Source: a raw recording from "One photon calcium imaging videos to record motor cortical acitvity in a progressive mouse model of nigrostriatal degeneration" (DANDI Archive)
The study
The authors use MitoPark mice, which gradually lose nigrostriatal dopamine neurons, and control mice. They image primary motor cortex (M1) repeatedly at several ages during a reach-to-grasp task, and ask how cortical activity and skilled movement relate to declining striatal dopamine.

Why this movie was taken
It is one of many recordings in that collection, not chosen for its content. It shows control mouse ncb1788 (non-parkinsonian) at the 16-week age point, freely moving. Excitatory neurons, listed as layer 5 intratelencephalic cells, express viral CaMKII-GCaMP6f, which brightens as calcium rises with firing. They are viewed from the side through a prism lens with a head-mounted one-photon microscope. Left: fluorescence with out-of-focus glow; any blood vessels look dark. Right: local dF/F in the same field, with field-wide changes removed and each pixel zeroed at its 25th percentile (black -0.5%, white +5.7%); active neurons appear as bright spots, but vessel edges can show with motion or width changes. The 20 Hz recording is averaged 7 frames to one (about 0.35 s per frame); this excerpt covers 0 to 59.45 s. No motion or bleaching correction was applied here. Reach times and scale are not given; orientation may be rotated or mirrored.

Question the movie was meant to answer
When and where are M1 neurons active in a control mouse during a reach-to-grasp session?

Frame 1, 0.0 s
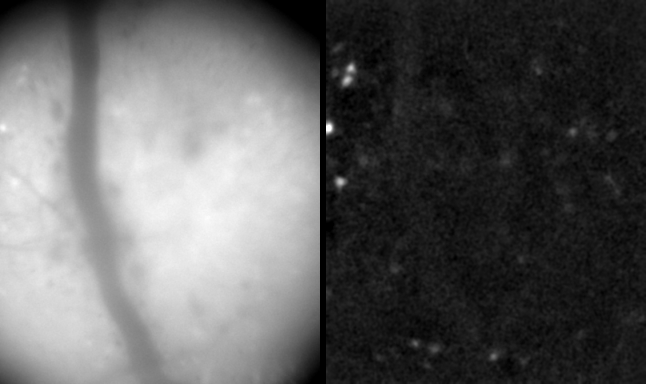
This is motor cortex in a control mouse, whose dopamine supply should be intact. Layer 5 intratelencephalic neurons normally combine thalamic, cortical and local input and project to other cortex and to striatum, where dopamine shapes how their signals are used in skilled reaching. When such a cell fires, calcium enters through voltage-gated channels, binds GCaMP6f and brightens it. A burst glows for some hundreds of milliseconds or longer, so the movie tracks bursts rather than single spikes. The experiment asks which cells become active, and when, during a reaching session; reach times are unknown here.

At the start, the population is sparsely active. Only a handful of compact, soma-sized spots stand clearly above baseline: a touching pair, probably two neighbouring neurons, and two more cells in the same narrow strip beside the large vessel, the brightest cut off by the field's edge. A few weaker cells glow across the vessel and in a loose row near one end of the field. Most of the tissue is near baseline, as expected if few neurons fire together. The vessel, dark because blood lacks GCaMP and haemoglobin absorbs light, hides any cells behind it. One frame cannot say whether these signals are rising or decaying.

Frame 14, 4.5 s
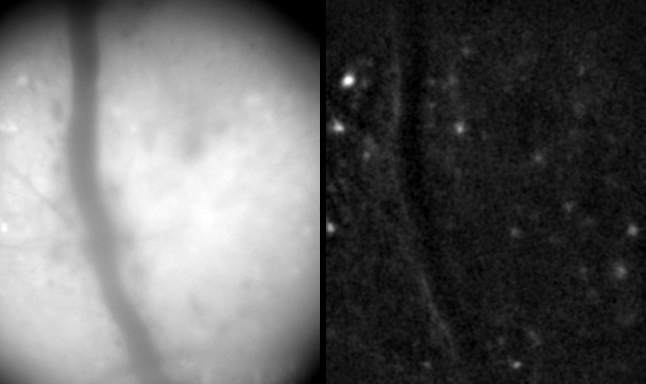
Activity passes from one small set of neurons to another, rather than the whole population rising together. In the strip beside the vessel, the upper cell of the touching pair dims to roughly a quarter of its starting signal by about 3.8 s, while its lower partner brightens sharply by 3.1 s and is still high at 4.5 s. Their separate time courses support two neurons, with renewed firing in only one. A third cell in the strip stays bright for about a second, then decays over about 3 s without a new rise, as expected when bursting stops and calcium is pumped out. Another at the field's edge has come on by 3.1 s.

Across the vessel, one cell peaks at 3.5 s, and others are bright at 4.5 s. Such staggered firing probably reflects different inputs to each cell; a link to reaching cannot be tested here. The brightest edge cell keeps fading, while a neuron about one soma width further in comes on at 2.8 s and more strongly at 4.2 to 4.5 s. The vessel's bright margin switches sides as the tissue moves, but by far less than a soma, so this is a neighbour firing and not the edge cell displaced.

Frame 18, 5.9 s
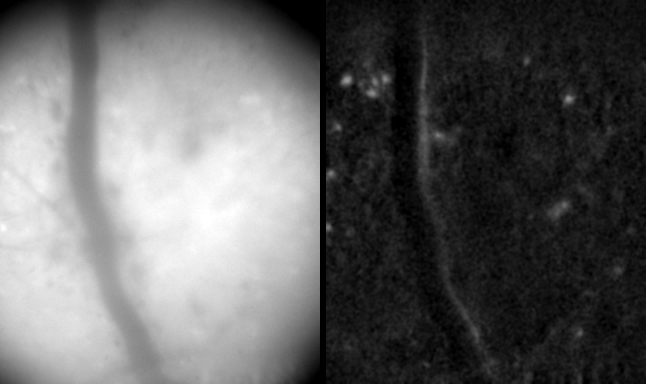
The active set turns over again: neurons that were firing around 4.5 s fall silent as a new local group switches on. The lower cell of the former pair stays bright until 4.9 s, then declines steadily to 5.9 s, and the cell across the vessel is almost gone by 5.6 s. Both look like calcium clearing after a burst ends.

Between that declining cell and the vessel, a tight cluster of about four spots rises together at 5.6 s and strengthens by 5.9 s. These are probably neighbouring neurons sharing an input, though some spots could be dendrites. Across the vessel, two cells appear by 5.2 s, peak near 5.6 s and start to fade, while an elongated signal, perhaps two touching cells, strengthens at 5.9 s.

The vessel's bright margin switches sides again as the tissue shifts by about a twentieth of a soma's width. That is too little to explain the cluster or the streaky spot touching the margin, so both are probably real calcium signals.

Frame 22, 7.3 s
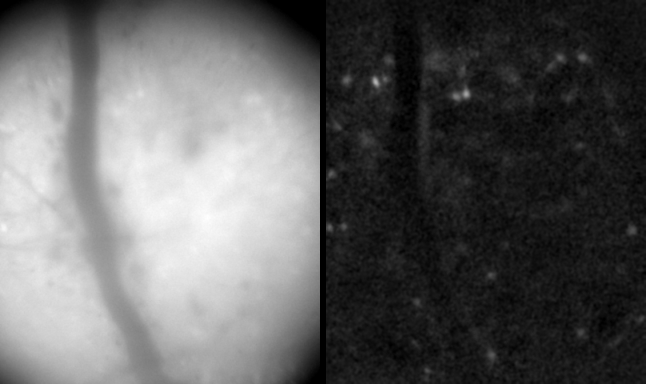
Firing now shifts to neurons across the vessel while most of the earlier group shuts down. The cluster no longer acts as a unit: one neuron keeps climbing to about 6.6 s and stays high through 7.3 s, while at least two neighbours lose part of their signal. This fits separate cells, with a shared input at onset, if there was one, and only one continuing to burst strongly. The elongated signal across the vessel is nearly gone by 7.3 s.

A soma there switches on at 7.0 s with a thin process leading to a fainter spot, and an adjacent cell joins it by 7.3 s. The process may be a dendrite carrying calcium, which a side-on prism view can capture, though overlap with another cell is possible. Two more neurons farther from the vessel rise modestly by 7.3 s, to about half the brightness of the first. Nearby diffuse glow is probably out-of-focus cells or neuropil, so this may be broader recruitment by a common input.

The streaky spot beside the vessel keeps fading as the margin partly re-brightens at 7.0 s, which also argues that it was a calcium signal and not movement.

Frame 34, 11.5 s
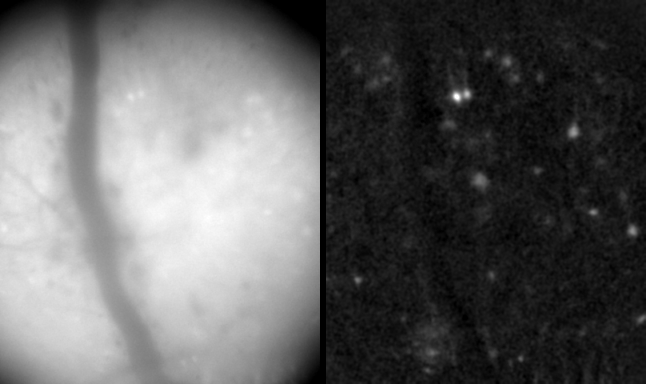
Activity swings from the cluster beside the vessel to a spread of neurons across it, and one pair fires a second time. At 8.0 s at least one neighbour rejoins the persistent cluster neuron, and they then fade together over about 2 s, so shared drive probably recurred. Across the vessel, a single neuron is bright by 8.7 s and decays until lost by 10.8 s, which looks like one burst followed by calcium clearance.

Several cells farther from the vessel come on at 9.4 to 9.8 s and peak between 9.8 and 10.5 s. The tissue moves only by a few hundredths of a soma's width then, so these are probably brief real bursts.

The pair active at 7.3 s falls to a faint glow, then its cell nearer the vessel leads a rise at 10.8 s and both are bright by 11.5 s, also in raw fluorescence. Neighbours that re-fire close together may share input. Thin, parallel processes run from this pair and from a neuron farther away, leaving their somata toward the same end of the vessel. Apical dendrites of pyramidal cells would be arranged like this, and the tissue is too still at 11.5 s for streaking by motion to be likely.

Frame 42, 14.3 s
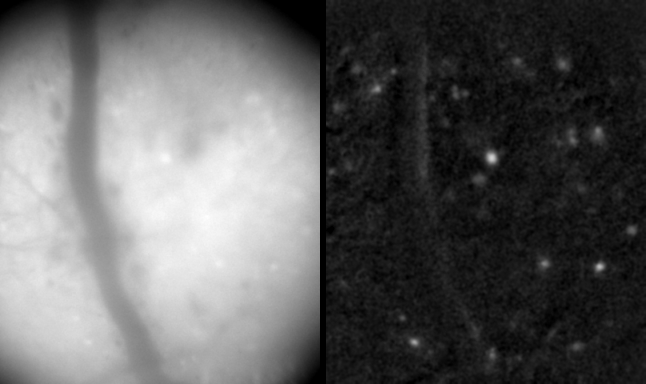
Firing passes from the twice-active pair to a group of neurons farther along the vessel on the same side, during the broadest co-activation so far. The pair peaks around 11.5 to 11.9 s, then dims sharply by 12.6 s, as expected once bursting stops and calcium is cleared. Around 12 to 13.6 s roughly twice as many cells are bright as in the preceding seconds, on both sides of the vessel and at the far end, so some shared drive is likely.

The new group overlaps in time but does not act as a unit. Its lowest cell peaks near 12.9 s. The middle one, already glowing at 11.5 s, dips, then re-brightens to a peak near 13.3 s. The upper one climbs from 12.6 s to about 14.0 s and is also bright in raw fluorescence. The staggered peaks suggest partly shared drive with different burst lengths, though they do not show one cell exciting the next.

Two separated neurons farther away come on by 12.6 s and stay bright through 14.3 s, probably from continued firing. In the strip, a compact spot by the vessel and a cell near the field's edge flash together at 12.6 s and fade. The vessel margin's late glow is probably movement or a width change.

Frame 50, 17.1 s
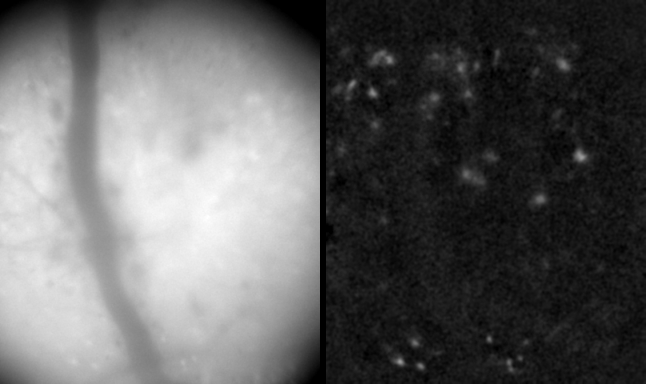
As one group winds down, firing resumes in separate local groups. The neuron that was brightest at 14.3 s declines over about 2 s and the two distant cells fade by 16.1 s, consistent with calcium clearance after bursting. A far-end neuron, already active at 14.3 s, peaks at 15.0 s, so the field is never wholly quiet. A neuron nearer the vessel appears at 14.7 s and is nearly lost by 16.8 s, like a single burst. The bright cell's neighbour rises again at 14.7 s and broadens by 15.7 s, probably as an adjacent cell joins.

From 16.1 s, clusters switch on toward both ends of the field and on both sides of the vessel, while much of the tissue between stays quiet. Many reach their peak by 16.4 to 16.8 s and are already a little weaker at 17.1 s, while two more neurons strengthen. Such near-simultaneous recruitment suggests a shared input, perhaps related to movement, but no behaviour is available to test that. The tissue hardly moves through this period and the cells hold their brightness as the vessel's glow fades, favouring firing over displacement.

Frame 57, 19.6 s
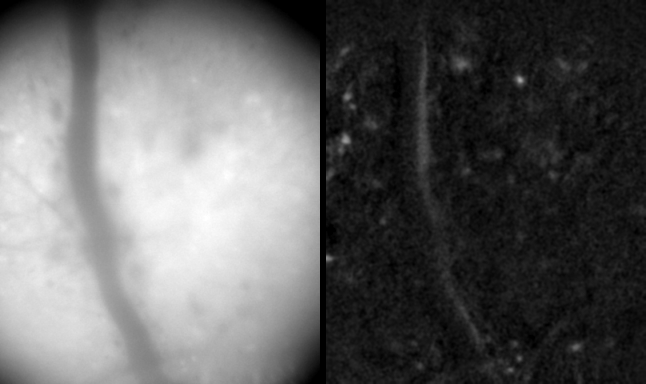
The broad co-activation at 17.1 s breaks up and a smaller, different set of neurons takes over. Most cells on both sides of the vessel dim by 17.8 s, consistent with calcium clearing after brief bursts, and the group on one side of it at the far end of the field is mostly gone by 18.2 s; its counterpart across the vessel glows on weakly.

A previously quiet neuron across the vessel appears faintly at 17.8 s, climbs to a peak near 18.9 to 19.2 s and stays bright at 19.6 s. That rise over about a second suggests sustained firing, and its fixed position argues against displacement. Two nearby neurons alternate: one fades as the other peaks near 18.2 s, then the first re-fires near 18.9 s, so they probably receive different timed drive.

The strip beside the vessel rejoins: one neuron flashes at 18.9 s and is fading by 19.6 s, when another farther along switches on. By then the vessel brightens along one margin and darkens along the other, reversing the 18.9 s pattern. This fits sideways tissue movement better than constriction, but the movement is about a twentieth of a soma's width, so the new strip signal is probably real firing.

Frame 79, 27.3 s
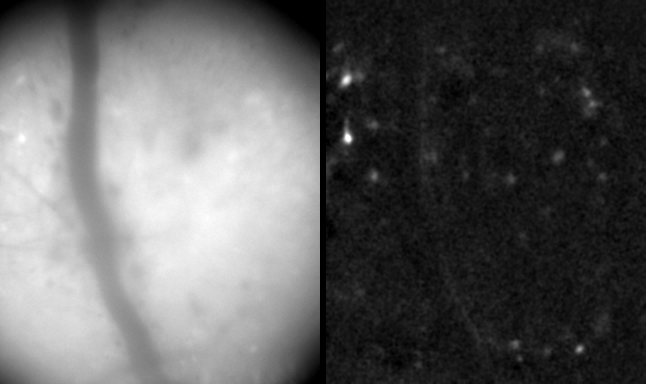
Firing narrows to a few scattered neurons, then returns strongly in two cells of the strip beside the vessel. Across the vessel, one neuron active at 19.6 s dims, recovers by 22.0 s, flares again at 23.4 s and is nearly lost by 24.8 s, when another brightens enough to show in raw fluorescence before fading by 27.3 s. A neuron near the field's far end stays visible from 21.0 to 27.3 s with two humps, so it probably bursts repeatedly.

In the strip, one neuron loses its 19.6 s signal, returns by 24.5 s and is very bright at 27.3 s; a second joins by 25.9 s and also strengthens. They may share late drive, but their onsets differ.

The first sends a thin process along the vessel's direction, like the 23.4 s cell. Its bright companion shows no such streak here, favouring an apical dendrite over motion. Two compact cells just across the vessel are active at 20.3 to 21.3 s and again near 25.5 s, one of them lasting to about 23 s. They coincide with the largest tissue shifts, but even these are only about a tenth of a soma's width, so the cells are probably firing, perhaps driven by the same movement that shifts the tissue.

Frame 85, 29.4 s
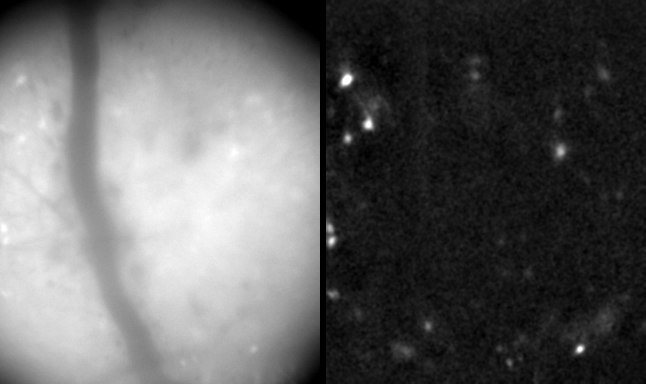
Firing spreads within the strip beside the vessel as one of its two bursting neurons winds down. The upper cell stays very bright and strengthens from 28.0 to 29.4 s, so it probably keeps bursting. The lower one dims steadily after about 28.0 s, as expected when firing slows and calcium is cleared, and its thin process fades with it, supporting a dendrite of that cell. Between them, a third neuron emerges near 28.3 s and climbs through 29.4 s, with a faint process and diffuse glow that may be its dendrite plus out-of-focus neuropil. Two touching cells at the field's edge rise from 28.7 s.

Across the vessel, a pair peaks near 29.0 s and begins to fade, while a more distant cell brightens by 29.4 s. The far-end neuron, which had sagged, re-fires from 28.3 s and more than doubles its signal by 29.4 s, in step with the strip. Rises this close together in separate places suggest a partly shared drive.

Tissue shifts between 27.6 and 28.3 s, as the vessel's glowing margin shows, but the new signals keep strengthening after it settles, favouring real firing. The shift may reflect the animal moving, so movement-related drive is possible but untested.

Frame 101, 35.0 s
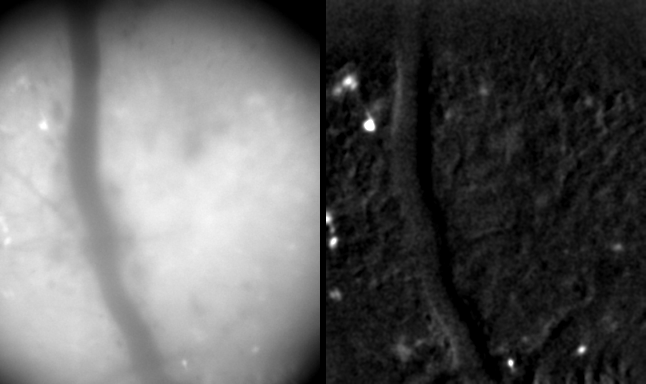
Long-lasting firing settles into a few neurons: the third cell of the strip, the touching cells at the field's edge and two far-end neurons. The third neuron weakens by about a third until 31.8 s, then climbs from 32.2 s and is brightest at 34 to 35 s, also in raw fluorescence, which suggests renewed bursting before its calcium had cleared. The edge cells stay very bright from 29.7 s onward and one far-end neuron from 30.4 s, so sustained bursting is not confined to one spot. The third neuron's process keeps the same attachment, favouring a dendrite. The diffuse glow beside it peaks at 31.8 s, when the soma is weakest, so it is probably mostly another out-of-focus source.

The upper neuron dims by 32.2 s and recovers by 33.9 s, while the lower one is lost. Nearer the vessel, two spots peak at 30.8 and 31.5 s and are almost gone by 33.9 s, like brief bursts. Across the vessel, the distant cell fades as another peaks at 33.2 s.

At 34.3 to 34.6 s a neighbour lights up beside the upper neuron, before the tissue jerks at 35.0 s. The upper signal's splitting is therefore probably two adjacent cells and not a motion artefact, although opposite vessel margins and relief-like texture do mark movement at 35.0 s.

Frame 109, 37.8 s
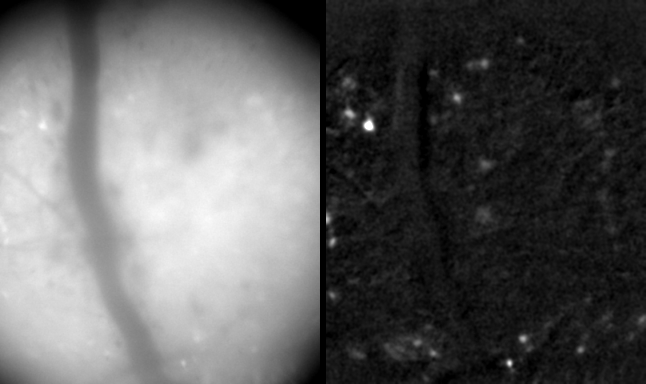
Firing spreads from a few persistent cells to scattered, mostly weak neurons on both sides of the vessel. The strip's third neuron stays bright but loses about a third of its signal by 36.4 s before recovering, so it probably bursts in waves. Its thin process fades by about 36.4 s while the soma stays active, perhaps because dendritic calcium clears sooner, though a focus change could also hide it. The upper neuron and its neighbour decline, and the touching edge cells weaken too. A small neighbour of the third cell appears at 36.0 to 36.4 s, weakens, then re-brightens at 37.8 s.

Across the vessel, one neuron flares at 36.0 s and decays; by 37.4 s the brighter end of this signal lies on its other side, probably an adjoining cell. One member of the pair that fired at 7.3 and 11.5 s switches on again by 37.8 s, this time with little sign of its partner, so their shared drive is not obligatory. Toward the far end, a group in the strip rises from 36.4 s, and a second cell joins the persistent one by 37.8 s.

The tissue stays displaced by less than a tenth of a soma's width as vessel margins and relief texture weaken, so the late onsets are more likely real firing.

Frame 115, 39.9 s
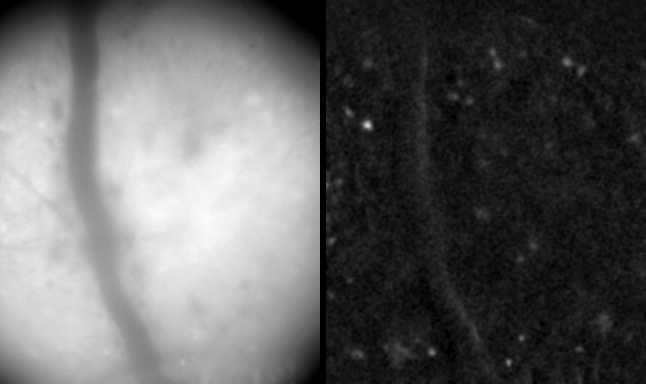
Firing in the persistent strip neurons winds down while brief, weaker bursts pass through other local groups. The third neuron's raw signal falls steadily from 38.1 s and is below half its 37.8 s level by 39.9 s. Its neighbour strengthens until 38.8 s, then fades too, so bursting has probably slowed or stopped in both and calcium is clearing.

Farther along the strip, a small cluster emerges by 38.5 s, is clear through 38.8 s and is nearly lost by 39.5 s. Its near-synchronous, short rise suggests a shared input.

Across the vessel, one neuron, the pair member that had re-fired, peaks at 38.1 s and decays as a weak neighbour appears by 39.2 s; another pair is clearest near 38.8 s. A distant soft source climbs from 39.2 s, probably the start of a new burst. The two persistent far-end cells weaken but remain visible.

At 39.9 s the vessel's margin glows along much of its length, indicating slight movement or a width change. The movement is far smaller than a soma, so weak spots away from the vessel are probably real.

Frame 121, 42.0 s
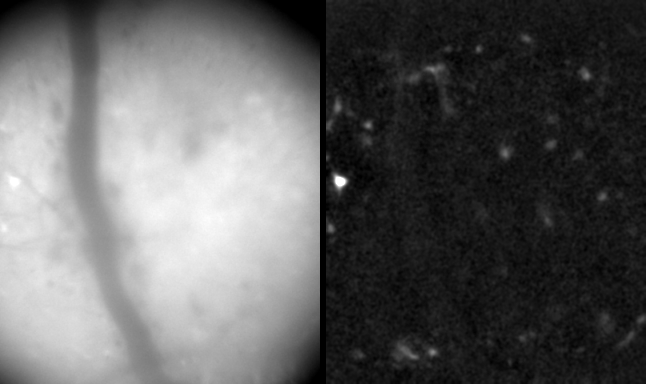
Strong firing resumes in the strip as another neuron takes over from the one winding down. This cell, nearer the field's edge, appears at 40.2 s, climbs steeply to 40.6 s and stays very bright through 42.0 s, also in raw fluorescence, so it probably sustains its burst. It sits where a cell was bright at the start of the movie, so it is probably the same neuron firing again. Farther along the strip, two touching cells rise together by 40.9 s and lose about half their signal by 42.0 s, perhaps after a brief shared input, while the previously dominant cell keeps losing calcium.

Across the vessel, one neuron switches on at 40.9 s and persists, and scattered weaker ones join.

A different kind of signal emerges at the vessel. A branched, non-soma structure appears faintly at 40.9 s; the part beside the vessel brightens by 41.3 s, while the segment lying over the vessel rises more slowly and is still climbing at 42.0 s. The tissue moves too little to create it. It could be branching dendrites; the slow spread at a vessel would also fit an astrocyte, if GCaMP leaked into one, since endfoot calcium in awake mice can start at hot spots and spread (PMC7758506). Neither is established.

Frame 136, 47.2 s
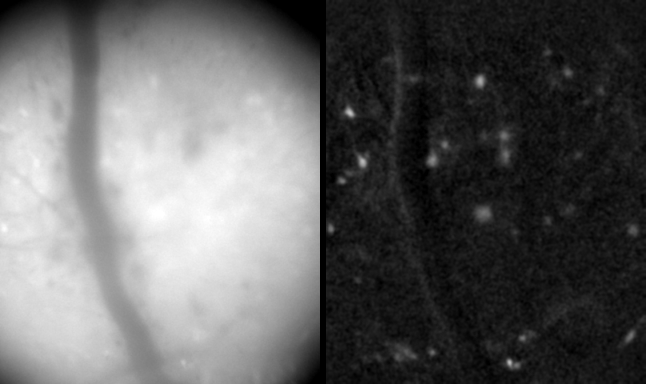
The neuron that had taken over the strip winds down as firing passes among its neighbours and cells across the vessel. It stays very bright to about 44 s, then dims steadily and is faint by 47.2 s. It needs about 3.5 s to halve, against 1.4 s when the same site decayed at the start, so spiking probably tapered off and did not stop at once. Other cells fire in between: an edge neuron in the strip peaks near 43.4 s, one by the vessel at 44.4 s and one across it at 44.1 s. Beside the fading cell, a short chain lights up by 46.2 s, and its upper member becomes a bright soma by 46.9 s. Another strip cell dips near 45.5 s and recovers, suggesting repeated bursts.

Across the vessel, a broad, soft source, probably an out-of-focus neuron, peaks near 44.8 s, fades and re-fires by 47.2 s. A compact cell rises from 46.2 s to become the brightest there.

The branched signal's outer arm is lost by 44.8 s, while the segment over the vessel peaks near 43.5 to 44 s and lingers through 47.2 s. This slow course around a vessel modestly favours an astrocyte process or endfoot, though a dendrite remains possible.

At 47.2 s the vessel's paired bands mark slight movement, but new spots touching it are compact and hold position, so they are probably neurons.

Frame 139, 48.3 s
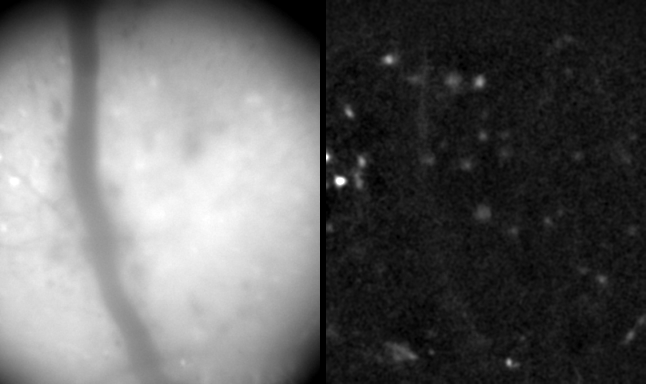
Firing surges back in the strip beside the vessel while the neurons across it mostly wind down. A strip neuron near the field's edge, only dim at 47.2 and 47.6 s, jumps by 47.9 s and stays very bright at 48.3 s, also in raw fluorescence. So steep a rise suggests an intense burst. Its position matches the cell that dominated near 42 s, so this is almost certainly the same neuron firing again before its earlier signal had fully gone. A second cell, cut off by the edge, and another close to the vessel also appear at 47.9 s, so a brief common input is possible. A neighbour below the earlier bright soma had already switched on at 47.6 s.

Across the vessel, a close pair fades by 47.9 s while an adjacent cell briefly brightens, then dims. Next to a steadily active neuron, a soft, probably out-of-focus cell emerges.

The vessel's bands vanish by 47.6 s, yet the spot touching it fades more gradually in place, so it is a real neuron and movement contributed little to its 47.2 s brightness.

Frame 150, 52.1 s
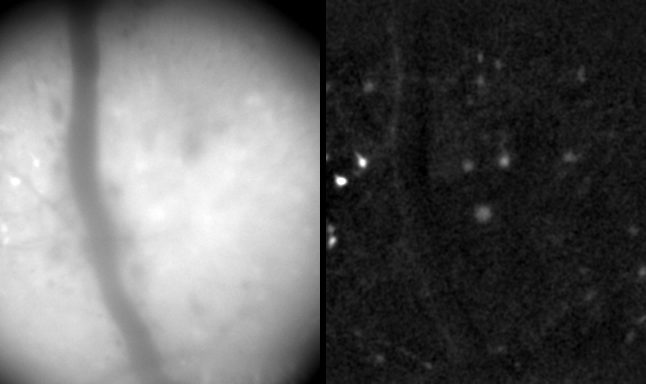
Firing in the strip beside the vessel becomes sustained in one neuron and then spreads to a second, while cells across the vessel take turns. The edge-side neuron that surged at 47.9 s stays very bright throughout, so it probably keeps spiking. Its neighbour nearer the vessel glows moderately until 51.4 s, then brightens sharply by 51.8 s and is still strong at 52.1 s, also in raw fluorescence, as expected from a stronger burst. The cell just below this neighbour fades over the same period, supporting separate neurons. Farther along the strip, an edge cell rises from 49.0 s, peaks near 50.7 s and stays on, with a second spot beside it by 52.1 s. The far-end group fades.

Across the vessel, two nearby neurons alternate: one peaks near 49.7 s, the other at 50.4 to 50.7 s, then the first recovers by 52.1 s. Differently timed inputs, or inhibition, could explain this.

At 52.1 s the vessel's opposite bright and dark margins suggest sideways movement, but by only a few hundredths of a soma's width. That cannot create soma-sized spots, so the strip neuron's rise and the faint new spots away from the vessel are probably firing.

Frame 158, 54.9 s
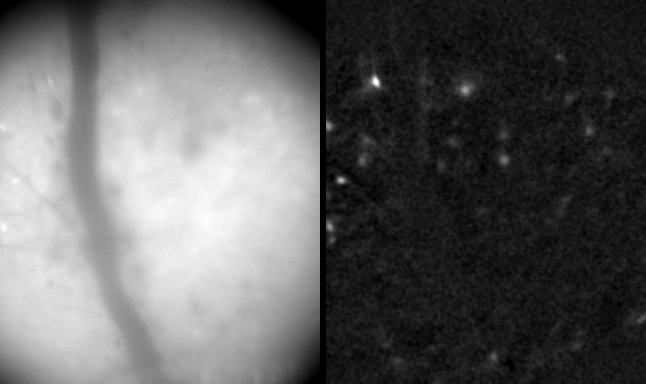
Firing leaves the strip's two dominant neurons and passes through a brief local chain across the vessel, then concentrates in two cells. The strip neuron nearer the vessel dims sharply by 53.2 s. Its edge-side partner holds longer but is clearly weaker by 54.6 s, so spiking has probably slowed in both and calcium is clearing. The soft, out-of-focus cell across the vessel also fades by 53.2 s.

By then a row of several neurons has switched on together, with a second, weaker group farther from the vessel, which suggests shared input. The row stays bright through 53.9 s while the vessel's margins reverse, favouring firing over displacement. By 54.6 s its lower members fade in place, while its upper cell, or an overlapping neighbour, brightens with a surrounding glow.

A different strip neuron, faint at 53.9 s, becomes intense by 54.6 s, with a thin process along the vessel, probably its apical dendrite. One neuron across the vessel dips, then re-fires by 54.6 s with a weaker companion.

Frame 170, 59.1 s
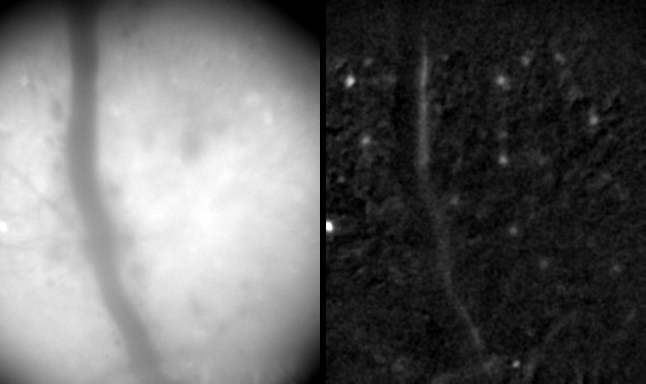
The network falls into a brief lull, then recruits scattered neurons again on both sides of the vessel. The strip neuron with the thin process dims over about 2 s, its process vanishing by 56.3 s, and the haloed cell across the vessel is almost lost by 57.0 s; both fit calcium clearance after bursting. The pair farther across also fades.

One neuron across the vessel switches on almost alone by 56.7 s, peaks near 57.2 s and is lost by 59.1 s, while a soft spot in the strip beside the vessel glows briefly near 57.5 s. By 58.4 s the fading pair re-fires, several neurons join around it, and strip and far-end cells brighten, suggesting partly shared input. An edge neuron in the strip never falls silent and intensifies from 57.7 s, also in raw fluorescence, so its bursting probably strengthened.

At 59.1 s, the vessel's switched bright margin and relief texture indicate tissue movement. Recruitment visible at 58.4 s precedes this, and the movement is about a twentieth of a soma's width, so the compact spots are probably firing; movement-related drive is possible but untested. Glow along the vessel margin itself is not.

